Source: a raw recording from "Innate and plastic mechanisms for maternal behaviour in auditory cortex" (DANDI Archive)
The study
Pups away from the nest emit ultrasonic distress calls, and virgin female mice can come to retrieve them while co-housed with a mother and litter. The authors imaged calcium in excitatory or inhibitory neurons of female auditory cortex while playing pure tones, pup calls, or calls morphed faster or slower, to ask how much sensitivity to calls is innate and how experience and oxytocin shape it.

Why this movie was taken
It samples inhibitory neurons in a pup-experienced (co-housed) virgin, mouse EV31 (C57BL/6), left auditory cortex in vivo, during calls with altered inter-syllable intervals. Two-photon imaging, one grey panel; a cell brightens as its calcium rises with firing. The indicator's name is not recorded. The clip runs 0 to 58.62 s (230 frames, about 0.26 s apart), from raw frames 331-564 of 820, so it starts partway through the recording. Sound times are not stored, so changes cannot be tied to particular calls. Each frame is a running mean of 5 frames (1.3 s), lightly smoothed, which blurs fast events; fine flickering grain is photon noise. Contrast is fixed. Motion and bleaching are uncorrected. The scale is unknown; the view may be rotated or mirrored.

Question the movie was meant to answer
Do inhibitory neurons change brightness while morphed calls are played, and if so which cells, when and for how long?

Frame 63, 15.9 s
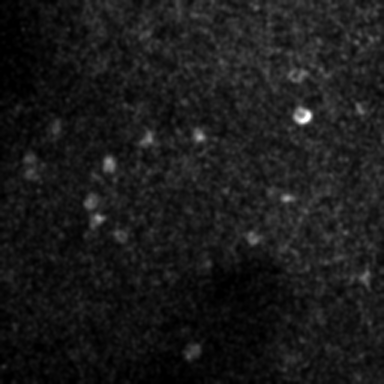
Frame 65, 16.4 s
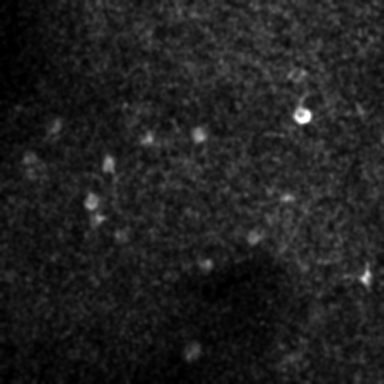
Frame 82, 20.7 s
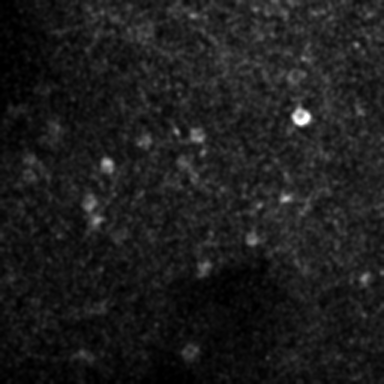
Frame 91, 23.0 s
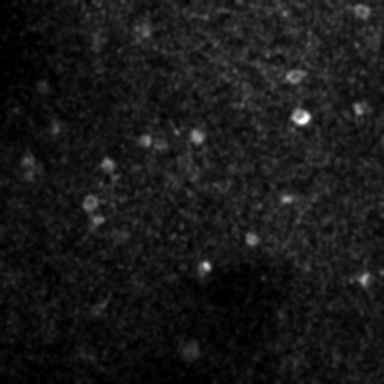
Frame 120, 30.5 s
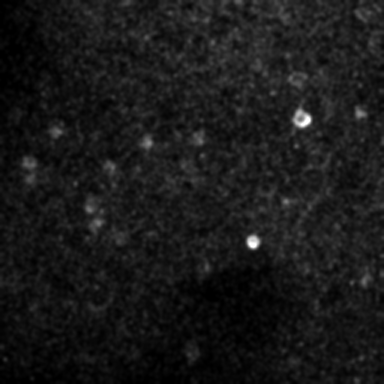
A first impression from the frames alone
Several tissue slides come just before, or run into, shared bouts of activity. Frames and notes: somata slide together at about 12.5-15, 28-30, 37.5-39.5, 43-44.5 and 47-48 s. The mesh brightens at about 16, 30.5-31.7, 38-40, 43.5-45.8 and 48.6-49.7 s, often while the tissue is fairly still at the peak. The notes treat slides and bouts as separate, competing explanations. Established elsewhere: movement and arousal change the firing of cortical interneurons. Inference: a body movement, arousal change or sound-evoked startle may shift the brain and also recruit inhibition, so motion could be a sign of the cause as well as an artefact. The 9 s bout has no noted slide, and this is only a handful of loosely timed events.

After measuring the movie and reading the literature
Tissue slides and brightening: only a weak link
In this one recording the brain slid slightly shortly before 4 of 9 waves of brightening, no more than expected by chance, and two other recordings of the same mouse show no such pairing, so it does not show that movement recruits inhibitory cells.

What would settle this claim is missing: no behaviour, no sound times, no structural channel, and only 230 of 820 frames, averaged. The simplest count also goes against it: a slide precedes 4 of 9 bout onsets within 2.3 s, as expected by chance (p=0.36).

What is seen: slow tissue shifts of up to about 2.5 display pixels, and repeated brightening of the process mesh, up to 1.5 times its median. Sideways shift does not explain the bouts: at one matched position the mesh runs from 221 to 351, and position explains no more than shifted controls. Bouts enlist different subsets, from 4 to 11 of 14 marked structures, and 4 of 14 fall at 45 s. I infer calcium activity, but depth shift is not excluded: the 17 s bout lifts 11 of 14, the vessel shadow brightens too, and texture was inconclusive. The brightest cell is clipped by the display and is no longer used as evidence.

For a link: speed leads mesh by 1.8 s at r=0.56, which no circular shift equalled, and the second half gives r=0.75. Speed is raised just before onsets (p=0.017), and more around them. Against: reversed surrogates p=0.135; dropping 42.5-47.5 s p=0.072; first half p=0.41. Speed 1-2.5 s before onsets is not raised (p=0.43). Four of nine onsets (7.7, 18.9, 37.4, 54.3 s) have no slide in the preceding 4 s, and two slides meet no prompt bout.

It repeats in 0 of 5 other movies with that order. Both others from this mouse are null, where an injected link of similar strength would be found in about 90 % of trials; a weak one would be missed. NV25 and EV44 show near-zero-lag coupling, also failing reversed surrogates. Pooled event counts are at chance (29 v 30.6).

Processing: the 1.3 s mean blurs order within about a second, but did not create a lead between independent simulated signals. The excerpt matters more: one minute holds nine bouts, and one episode carries much of the statistic.

A sound-locked cause was tested only with a guessed 40-frame cycle: no fit here for mesh or motion (p=0.50, 0.62), though mesh fits in EV44 (p=0.0004).

Best reading: mostly chance overlap of two slow processes, perhaps an intermittent movement link. Movement, arousal and startle are untested. Nearest opened paper, PMC13326863, already shows twitches modulating auditory-cortex neurons; only the inhibitory, pup-experienced setting would be new, and it is not shown. The source paper could not be opened.

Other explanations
1. Movement/arousal drives both slide and inhibitory firing: about 20 %. Seen: coincident motion and brightening; untested: any movement, arousal or cause. For: speed raised around onsets; NV25. Against: 0 of 2 same-mouse repeats; bouts without slides and the reverse.
2. Sound triggers both: about 10 %. The needed test (real sound times) cannot be run. A 40-frame (10.24 s) cycle guessed from frame counts folds well for mesh in EV44 (p=0.0004), weakly in rec_15980553 (p=0.04), and for motion in EV105 (p=0.02), but neither mesh (p=0.50) nor motion (p=0.62) in the main movie; 12 such tests were made.
3. Optical/depth artefact makes most of the brightening: about 10 %. Against: at matched sideways position (within 0.35 px, 22 frames) mesh spans 221 (14.6 s) to 351 (44.8 s); position explains 34 % of mesh variance v null 95th percentile 38 %. Of 14 marked structures, those up by over 25 % number 6, 11, 7, 7 and 4 in the bouts at 9, 17, 31.5, 45 and 49.5 s, and 4 of 14 fall at 45 s: not one common gain. For: the 17 s bout lifts 11 of 14; even the vessel-shadow region brightens with bouts; depth shift can alter cells differently; the fine-texture comparison (r 0.52-0.73) was inconclusive. The needed structural channel does not exist.

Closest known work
NEAREST OPENED: PMC13326863: whisker twitches with whole-body twitches and pupil dilation, spontaneous or tone-triggered, modulate 399 of 6,359 auditory-cortex neurons. Same: area, two-photon, brief movement and sound. Differs: excitatory neurons in that imaging, and movement was measured. What would be left as new is only inhibitory cells in a pup-experienced female, and this movie does not establish it.
PMC5030095 (opened): locomotion raises VIP, SST and PV activity in visual cortex during visual stimulation; differs in area and measured running.
PMC6769006 (opened): some inhibitory neurons track locomotion and others are suppressed, in inferior colliculus shell.
PMC7318612 (opened): depth motion distorts VIP-synapse calcium during running; correction changed its correlation with speed. Has the structural channel missing here.
PMC6751373 (opened): movement lowers stimulus-related spiking in auditory cortex.
PMC8387235 (opened): related co-housing study; nothing relevant in passages seen.
PMC9905016, PMC10499203 (openings only): sound-evoked V1 activity predicted by small body movements; auditory cortex encodes sound and locomotion speed.

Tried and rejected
CORRECTED: the first version used the brightest cell (R1) as unchanged at 45 s. Display saturation fills 33-40 % of its region there, so its flat reading is uninformative and is withdrawn; 'mid' (up to 37 % clipped, 28 % at its 31.5 s rise) gives only a lower bound for that rise.
Raw speed against upper-field mesh (r 0.41 at 1.5-2 s), superseded by the smoothed measure with shift controls. Signed position against mesh (dx -0.45, dy +0.45): not above the shift null for a quadratic fit. Automatic 135-ROI picking: mostly mesh specks; replaced by hand-marked structures; the 'top' ratio +6.37 comes from a near-zero baseline and is unused. Folding at periods of 20-69 frames: exploratory. First script failed.

